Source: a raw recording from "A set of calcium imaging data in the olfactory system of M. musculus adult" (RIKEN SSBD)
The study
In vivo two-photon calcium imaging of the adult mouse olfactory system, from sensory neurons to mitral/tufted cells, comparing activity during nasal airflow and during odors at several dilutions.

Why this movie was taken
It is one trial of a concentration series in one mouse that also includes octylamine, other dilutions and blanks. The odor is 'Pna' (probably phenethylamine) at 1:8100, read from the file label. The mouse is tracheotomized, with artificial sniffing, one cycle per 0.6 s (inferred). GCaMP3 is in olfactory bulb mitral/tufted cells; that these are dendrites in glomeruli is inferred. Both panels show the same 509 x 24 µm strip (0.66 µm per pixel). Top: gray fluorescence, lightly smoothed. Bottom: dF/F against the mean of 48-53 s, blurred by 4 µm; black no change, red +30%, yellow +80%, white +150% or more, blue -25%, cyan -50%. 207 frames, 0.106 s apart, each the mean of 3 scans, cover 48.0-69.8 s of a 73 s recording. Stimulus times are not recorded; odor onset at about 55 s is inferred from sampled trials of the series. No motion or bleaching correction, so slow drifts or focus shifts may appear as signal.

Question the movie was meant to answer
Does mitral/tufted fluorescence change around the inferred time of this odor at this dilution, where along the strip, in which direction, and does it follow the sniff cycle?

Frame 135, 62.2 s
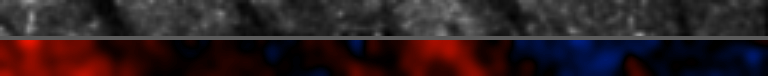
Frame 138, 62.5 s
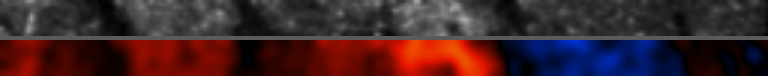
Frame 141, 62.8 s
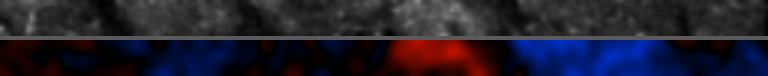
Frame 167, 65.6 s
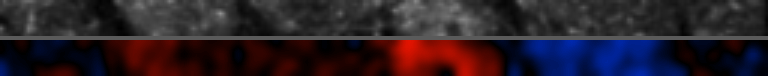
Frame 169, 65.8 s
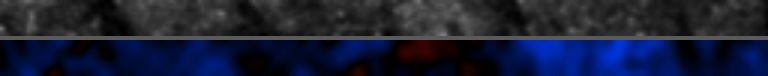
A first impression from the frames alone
The most excited glomerulus ends up low in calcium and weakly sniff-modulated for over 7 s. Seen: GCaMP3 falls from strong excitation through baseline at about 62.1-62.2 s, reaches about 16% below it near 64 s, and is still 9-13% low at the end. Its sniff swings shrink to about a third of their pre-odor size and then partly return, while the second and fourth glomeruli keep cycling. Known: the tufts receive sensory glutamate and periglomerular inhibition. Inference: low level plus low gain suggests loss of both odor and airflow input, through sensory desensitization, presynaptic inhibition or lasting tuft inhibition, and not just subtraction from an intact rhythm. An indicator floor, or a few percent of drift, could shrink the swings too. Smaller undershoots in the blank and at 1:300 show that it recurs.

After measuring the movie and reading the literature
After a strong odor, one glomerulus stays dim
After a phenethylamine puff ended, the smell-processing unit (glomerulus) that had responded most strongly sat below its starting calcium level for at least 7 seconds with weakened sniff-by-sniff pulsing; two stronger doses of the same odor gave a milder version, but the cause is untested and slow drift may exaggerate it here.

Mitral and tufted dendrites pulse with each artificial sniff even without odor, because airflow drives their sensory input. The question is what remains of that pulse after a strong odor.

First, what speaks against the finding. G5 was already sinking before odor, and a straight line through that decline reaches the level seen at 64 s. The unexcited right end also falls and loses a third of its rhythm. Excitation alone does not produce the effect: only 5 of 14 excited glomerulus-trials show a reduced rhythm afterwards, and response size does not predict the post-odor level (Spearman 0.04). In the blank, which itself evokes a response, G5 dips with its rhythm intact.

What remains is still substantial. In this movie G5 reads -16% at 63-65 s and -13% after 67 s in the dF/F panel. Its sniff amplitude falls to 0.29 (0.13-0.42) of pre-odor and returns to only 0.44 (0.36-0.53), while G1-G3 stay near 1 and G4 rises. The level rises slightly when drift would have carried it lower. The dip follows the glomerulus outline, and lateral shifts are at most 0.15 px. Two further phenethylamine trials with flat baselines show the low level and reduced rhythm (0.57 and 0.76), so G5 does it in 3 of 3; after octylamine G3 and G4 do it and G5 does not. Averaging of scans cannot create the change; the chosen baseline and uncorrected focus can alter its size.

The cause is untested. Level and rhythm falling together suits reduced input, and mitral/tufted suppression usually accompanies less glutamate (PMC8059884). But within the post-odor period the covariation is looser (r = 0.45-0.92), and a cooperative indicator near its floor predicts similar shrinkage of an unchanged calcium rhythm. The first reader's statement that this is not just subtraction from an intact rhythm is therefore undecided. Axon calcium or glutamate in G5, repeated trials and focus control are needed and are not in this dataset as opened.

The nearest opened work is PMC8059884, whose suppression window ends half a second after odor; PMC4585128 shows post-odor habituation of peripheral origin. What I did not find in the passages read is a dip of over 7 s combined with a weaker airflow rhythm. The probable source paper and an 'afterimage' paper could not be read. I class this as a new case of a known kind, in one mouse, with modest interest.

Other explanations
1) Lower calcium with an intact calcium rhythm, compressed near the GCaMP3 floor (about 25%). For: a floor at -0.30 to -0.345 with Hill coefficient 2-3 predicts amplitudes of 0.010-0.038, 0.028-0.049 and 0.032-0.052 for the three post periods; observed 0.023, 0.039, 0.045. Against: floor is assumed; blank and 1:100 have similar dips but rhythm ratios about 1 and 0.65. The blank was about twice as bright with a weaker rhythm, so this is weak evidence.
2) Tuft after-hyperpolarisation or local inhibition with rhythm loss (about 20%). No direct evidence for or against; the output-dependence argument failed over 14 events.
3) Lateral suppression from other glomeruli (about 10%). For: G2 and G3 are suppressed with smaller rhythm during 1:300. Against: G5 stays low at 67-70 s when G1 is at or below baseline.
4) Drift or axial focus (under 10% as the whole cause; likely a substantial part of the level in this movie). For: pre-odor slope extrapolates to -0.25 at 64 s; G6 falls and weakens too. Against: level recovers slightly after 64 s, neighbours G1-G4 keep their rhythm, dip outlines G5, and flat-baseline trials repeat it.
5) Baseline raised by trace odor (about 10%, may overlap). For: the 'blank' evokes +34% in G5. Not testable here.

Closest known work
Nearest opened: PMC8059884 (keyword passages). Same: MT dendrite responses below baseline, with matching glutamate suppression. Differs: window ends 0.5 s after odor offset. Left as new, in the passages read: a dip lasting over 7 s after strong excitation, together with a weaker airflow rhythm.
PMC4585128 (passages): after 30 s odor, MT GCaMP2 responses fall to about 70% for minutes with nerve-stimulation responses spared, so peripheral. Differs: tests odor responses, not resting level or airflow rhythm.
PMC6397952 (passages): MT spikes signalling concentration decreases, on a single-sniff scale.
PMC7378796 (passages): sniff-locking, no post-odor loss in those passages. PMC13116878 (passages): basal activity partly airflow-driven.
PMC3610170, PMC7335155, PMC8275716 (passages): nothing matching. PMC5719977, PMC11908152, PMC4219419: keyword searches had no match. PMC4672005 (passages): nothing matching.
PMC3761593 ('odor afterimage', title only) is not open, so a likely relevant paper is unchecked.

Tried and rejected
Withdrawn after checking: undershoot depth follows response size (14 events, Spearman 0.04, p = 0.89). Weakened: one common level-rhythm line (within-post r 0.45-0.92). Lateral motion, duplicate frames, neighbour bleed and fit noise rejected. Drift not rejected as a contributor. Indicator floor not rejected. Scan averaging rejected (95% pass, constant). My gray-panel 29% is scale-inflated (slope about 0.5). The first panel comparison crashed on a label and was rerun.

